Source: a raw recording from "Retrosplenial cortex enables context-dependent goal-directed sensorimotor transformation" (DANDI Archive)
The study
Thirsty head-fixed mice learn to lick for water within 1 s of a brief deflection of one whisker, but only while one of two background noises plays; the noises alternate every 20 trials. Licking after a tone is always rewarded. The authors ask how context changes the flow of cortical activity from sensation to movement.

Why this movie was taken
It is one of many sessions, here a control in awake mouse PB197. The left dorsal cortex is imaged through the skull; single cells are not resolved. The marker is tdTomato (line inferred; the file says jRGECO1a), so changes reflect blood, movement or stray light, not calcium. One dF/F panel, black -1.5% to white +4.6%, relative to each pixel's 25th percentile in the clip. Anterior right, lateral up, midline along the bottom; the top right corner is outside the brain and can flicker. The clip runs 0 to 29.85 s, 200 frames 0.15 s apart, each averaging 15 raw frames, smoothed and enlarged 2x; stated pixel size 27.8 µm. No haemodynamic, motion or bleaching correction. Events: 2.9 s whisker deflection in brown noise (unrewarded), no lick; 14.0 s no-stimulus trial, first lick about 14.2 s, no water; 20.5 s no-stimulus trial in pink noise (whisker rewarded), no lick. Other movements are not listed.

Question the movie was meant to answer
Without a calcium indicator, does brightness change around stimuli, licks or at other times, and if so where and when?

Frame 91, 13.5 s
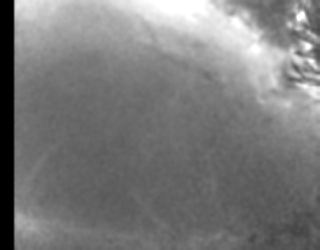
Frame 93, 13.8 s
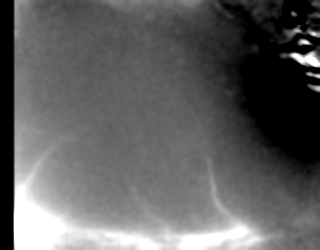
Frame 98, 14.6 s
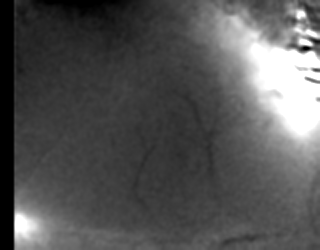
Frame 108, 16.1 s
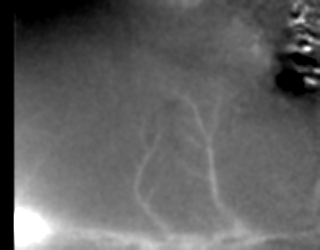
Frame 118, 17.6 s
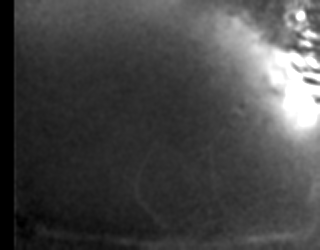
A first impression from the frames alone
Veins brighten in two patterns: only near the sinus at 13.8 s, along the whole tree by 16.1 s. Seen: at 13.8 s the sinus strip is very bright. The anterior trunk and posterior vein are bright mainly in their sinus-side segments, and only the lower end of the middle vein shows. At 16.1-16.2 s the sinus strip is weaker, but the middle and anterior veins are bright up to their fine upstream branches. Known: pressure transmitted from the sinus should act first on downstream veins, whereas oxygenated blood from tissue enters at the upstream branches. Inference: two venous processes may occur within 2.5 s, fast sinus-side emptying with body movement before the lick and slower whole-tree washout or volume loss after it. The notes treat vein brightening mostly as one phenomenon with several possible causes. A tilt whose effect falls off with distance from the midline could mimic the first pattern.

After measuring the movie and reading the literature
Some brain veins pale first near their drain
In two of three head-fixed mice without a calcium sensor, some surface brain veins brightened abruptly near the midline sinus only, and in one clip from each of these mice the whole vein brightened more gradually about two seconds later, so two different changes in venous blood are likely, though their causes were not tested.

The cause of these changes could not be tested: body movement and pressure were not recorded, there is one wavelength, and there are no raw frames to register. What can be tested is whether veins brighten in two different ways, and in some they do.

Haemoglobin absorbs both the exciting light and some emission, so a vein brightens against its surroundings when it holds less blood or better-oxygenated blood. At 13.8 s the anterior trunk brightened near the sinus by 0.46% while its upstream part did not change (0.02 +/- 0.02). At 15.5-16.8 s the sinus-side change was similar (0.54%) but the upstream part also brightened (0.37%). The tissue gradient was fitted out, so the finder's first refutation test fails to refute. The early event switched on and off between adjacent frames; the late one climbed over about 0.75 s.

Counts limit the claim. Fast changes are more outlet-weighted than slow ones in 5 of 11 vein traces, 3 of 4 movies and 2 of 3 mice; PB196 gives 0 of 3. The full sequence was measured in 2 of 4 movies. In the main movie the middle vein gained nothing early and the posterior vein had the same profile both times, which corrects the first reader.

Could processing have made this? Frames average 15 raw frames, so switching is resolved only to about 0.15-0.3 s; averaging and 0.8 px smoothing cannot make two profiles along one vein. The percentile baseline is a constant per pixel and cancels in frame contrasts. Display clipping was checked and missed the main-movie vein windows. The excerpt is 30 s, so frequency in the session is unknown.

Movement is the serious rival. The field shifted, and the early profile is displaced 1-2 px. Simulated shifts and blur do not match the measured profiles, and at rows where the anterior vein brightens the middle vein does not, but a vessel-specific focus effect remains open.

I lean to brief outlet emptying followed by ordinary hyperaemia. Against a simple pressure-cuff account, the vein showed no extra upstream filling on release: it fell more on the sinus side.

The nearest known result is early haemoglobin loss in draining veins at locomotion onset (PMC11931294). What is left as new is the profile along single veins and its speed. The source-paper passages I read do not mention it. Next test: registered raw 100 Hz frames, two-wavelength reflectance and body video.

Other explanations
(a) Tilt, defocus or displacement, 30%. For: simultaneous frontal darkening; early profile displaced 1-2 px, antisymmetric change -0.18; in single-frame steps the antisymmetric part is typically 5-31% of the symmetric part, so some movement is present. Against: simulated shifts give a larger antisymmetric than symmetric term, and simulated blur gives dark flanks about a third of the peak where about 6% is seen; at equal midline distance the anterior vein gains +0.54 and +0.41 while the middle vein does not (-0.03, -0.08) (one event). The simulation assumes a Gaussian vein of unknown depth; vessel-specific focus is not excluded.
(b) Additive stray light over dark veins, 10%. For: frame-to-frame vein contrast correlates with adjacent tissue (r 0.74, 0.53, 0.78). Against: tissue under the middle vein rose more (0.64 to 2.07) than under the anterior vein (0.61 to 1.57) without a gain in contrast.
(c) One process at two strengths, 20%. For: PB196, and the posterior vein here. Against: anterior sinus-side changes match (+0.46, +0.54) while upstream differs (+0.02, +0.37).
(d) Active vein or sinus constriction, 5%: switching within one frame is too fast for smooth muscle (established knowledge).
These overlap, since movement and blood changes can add.

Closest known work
Nearest: PMC11931294 (opened; Eyre et al. 2025). Large draining veins from the sagittal sinus lose total haemoglobin at locomotion onset before whisker-region vessels gain it; the authors suggest raised intracranial pressure but did not measure it. Same: early draining-vein loss then hyperaemia in awake head-fixed mice. Differs: one region per vein, locomotion averages, four-wavelength reflectance. Left as new: the profile along a single vein and the switching within one frame interval; both only as far as my searches and the passages read go.
PMC11924840 (opened): modelling argument that raised intracranial pressure collapses the outflow cuff first and dilates veins upstream. The outlet part matches; the upstream dilation is not supported here.
PMC4181491 (opened; abstract): most dural vessels constrict in locomotion while pial veins dilate slowly.
PMC12119086 (opened): GFP fluorescence rises about 1% at locomotion onset, attributed to vessels; the sagittal sinus is suspected to contribute.

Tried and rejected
Raw vein brightness was rejected because tissue gradients and per-pixel baseline offsets leak in; local profile fits and frame contrasts were used. The first 25 px of the posterior trace (saturated corner) and the PB198 posterior trace (missed the vein) were left out. Registration is impossible on dF/F frames; shift, blur, narrowing, fading and stray light were simulated. Principal components mixed patterns with edge movement and were not used. Display clipping was a real worry because the early frontal area is black; it did not touch the main-movie vein windows, and 3-7% white clipping in one PB198 window at frames 23-24 makes that early value slightly low. The upstream dip on release was dropped as evidence for damming. Several searches added little.

